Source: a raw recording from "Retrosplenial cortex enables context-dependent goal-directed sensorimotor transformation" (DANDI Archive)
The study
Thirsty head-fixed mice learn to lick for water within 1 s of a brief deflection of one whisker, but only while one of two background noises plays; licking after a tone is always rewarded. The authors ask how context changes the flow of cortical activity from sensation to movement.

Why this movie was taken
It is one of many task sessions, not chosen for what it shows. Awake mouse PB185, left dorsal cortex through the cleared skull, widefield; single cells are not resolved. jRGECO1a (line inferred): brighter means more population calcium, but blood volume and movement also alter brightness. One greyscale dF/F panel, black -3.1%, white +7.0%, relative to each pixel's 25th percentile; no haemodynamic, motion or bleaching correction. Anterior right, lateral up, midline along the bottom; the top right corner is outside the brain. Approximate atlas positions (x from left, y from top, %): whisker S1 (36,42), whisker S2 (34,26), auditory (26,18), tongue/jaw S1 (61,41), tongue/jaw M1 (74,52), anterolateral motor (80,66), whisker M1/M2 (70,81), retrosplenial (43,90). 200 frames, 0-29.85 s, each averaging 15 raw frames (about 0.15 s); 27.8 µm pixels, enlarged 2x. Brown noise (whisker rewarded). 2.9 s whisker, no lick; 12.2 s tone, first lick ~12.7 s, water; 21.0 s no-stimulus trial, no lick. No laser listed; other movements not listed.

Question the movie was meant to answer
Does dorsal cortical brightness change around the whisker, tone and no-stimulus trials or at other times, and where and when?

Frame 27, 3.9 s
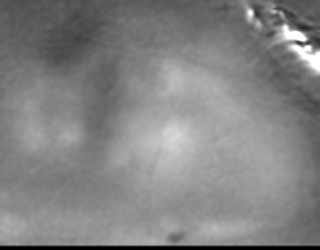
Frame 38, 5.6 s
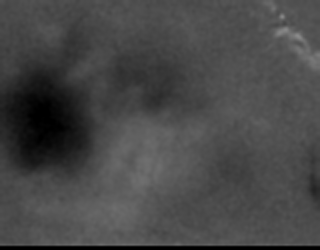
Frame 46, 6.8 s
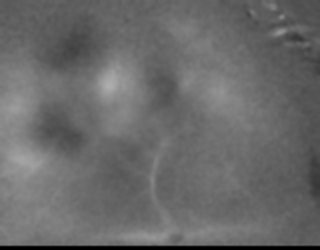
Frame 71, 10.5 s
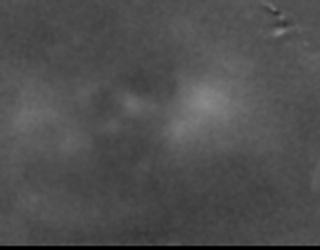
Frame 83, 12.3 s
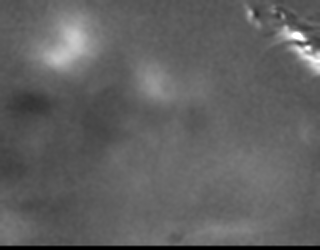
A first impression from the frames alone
Lick and no-lick trials share nearly the same cortex-wide sequence. At 3.9 s and at 12.4-12.8 s the same set appears: a limb S1 peak, a lateral orofacial focus, a medial strip and a rounded frontal lobe, with whisker S1 spared. Both then contract into limb S1 with a backward shift and fade after about 1.5 s. The first began 0.7-1 s after the whisker deflection, about when the response window closes, with no lick. It may be a late or aborted response, an uninstructed posture change, or a reaction to a missed reward. If the template is common, frontal activation around licks partly reflects body movement, which bears on any claim about sensory-to-motor flow.

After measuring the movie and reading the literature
One no-lick trial resembles a lick trial
In one mouse, one trial scored as "no response" contained, about 0.9 s after the whisker was touched, nearly the same two-step wave of cortical activity as a rewarded licking trial, most likely because the animal moved or licked too late to be counted, although no video was available to test that.

No video or lick trace is in these files, so what the mouse did cannot be tested. What follows is one pair of events, with a cause that is inferred.

The whisker trial at 2.9 s was scored as no response. About 0.9 s later the cortex did nearly what it did in the rewarded tone trial: limb S1, a lateral orofacial focus, a medial strip and the frontal lobe brightened together; frontal and medial signals then fell while limb S1 stayed bright and drifted backward. Early maps match early and late match late (0.79, 0.73; crossed 0.33, 0.42). Processing does not explain this: excluding clipped pixels leaves 0.74 and 0.65, subtracting each event's own baseline removes the shared percentile offset, and averaging 15 raw frames cannot invent two ordered maps, though it blurs onset order within 0.15 s. The missing haemodynamic correction could contribute, chiefly to the medial strip. Event-free surrogates give p = 0.001 after global regression; the strictest surrogate gives 0.14. Unlike the earlier event, the tone trial starts in auditory cortex, and whisker S1 is weakly active in both.

It is not the rule. A clean match follows 1 of 9 no-lick trials in four jRGECO1a movies; two others, in PB178, match moderately with limb S1 leading. Two of three lick trials show it, and no tdTomato trial. The same mouse also shows the frontal part between trials with little limb S1, and a scored lick with almost none of the sequence. Two components that often coincide fit better than one fixed program.

Movement is the likeliest cause. Tissue outside the brain shifts at the start of both events, and cortical brightness follows that motion. But the shape of the shift does not identify a common movement: the tone trial resembles other bouts (0.91-0.97) more than it resembles the no-lick event (0.56), and only 2 of 7 bouts carry the full sequence. Timing suggests a late lick, since the lead seen before the tone lick would put contact at 4.0-4.3 s, just after the window closed. Forelimb or postural movement alone is nearly as plausible.

The paper's imaging claims rest on the first 120 ms, so this event does not touch them; its text already suggests a late movement-driven component. The nearest opened paper, PMC8285666, shows movement widening activity in a related task. What is left is a single example and a caution: 'no lick' is not the same as 'still'.

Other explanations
(1) Forelimb or posture movement without licking, ~30% (part of the 75%): for, limb S1 dominates and outlasts the rest; limb-led episodes occur without scored licks in PB178, at 20.25-21.3 s partly inside the enforced pre-trial no-lick window; against, A has orofacial and frontal parts as in B.
(2) Aborted response or reaction to missed reward with no movement, ~10%: for, onset near window end; against, the edge moves at the same frame, and a similar frontal event occurs between trials.
(3) Mainly blood volume, motion or light artefact, ~10%: for, no correction was applied, and midline and vessel brightening also occur in tdTomato; against, fast focal limb and orofacial foci, and no template in tdTomato although its edge moves. My in-brain registration failed (shift for B implausible), so brain motion is not excluded by measurement. The medial strip is the least secure part.
(4) Chance or global signal, ~5%: against, event-free surrogate p = 0.001; for, the strict surrogate p = 0.14 after global regression and n = 2 events.

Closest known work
Nearest: PMC8285666 (opened, passages), the same kind of whisker-to-lick task with widefield RCaMP. Same: movement adds widespread cortical signal; restricting to trials without jaw movement confines delay activity to ALM. Differs: averages; anticipatory movements absent on average in misses; no limb S1 tail in the passages read.
PMC7332290 (opened, passages): tongue, whisker and hindlimb video correlate with a limb, facial and frontal network in a lick task. Same: the network. Differs: zero-lag maps, no single-trial comparison.
PMC9671502 (opened, passages): limb cortex most informative before self-initiated lever pulls, with correlated paw movements and licks. Differs: lever task, decoding.
PMC13313688: source, opened.
PMC11016285, PMC12779545: abstracts only, not opened. Musall et al. 2019: cited in the source, not opened.
Left as new: one uncounted example of the two-phase order, frontal off before limb, shared by a hit and a trial scored as no-lick.

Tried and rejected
- Edge displacement as evidence for the same movement: withdrawn; the shape is generic across bouts, though one pair of frames reached 0.68.
- General template of no-lick trials: rejected, 1 of 9 clean.
- Any scored lick evokes it: rejected, rec_16213990 does not.
- Fixed order: rejected, PB178 is limb first.
- Any edge movement evokes it: rejected, 2 of 7 bouts. The independent bouts at frames 118, 146 and 183 give early/late r 0.86/0.64, 0.57/0.83 and 0.14/0.55, at about half the amplitude or less. Values for bouts 22 and 77 overlap A and B and are not independent.
- Whole-movie surrogate after global regression: not significant, p = 0.14.
- In-brain registration: failed, no conclusion.
- Edge-motion detector flags no bouts in rec_16213990 and rec_16213888, so it cannot show stillness there.
- Clipping as cause of the similarity: rejected.

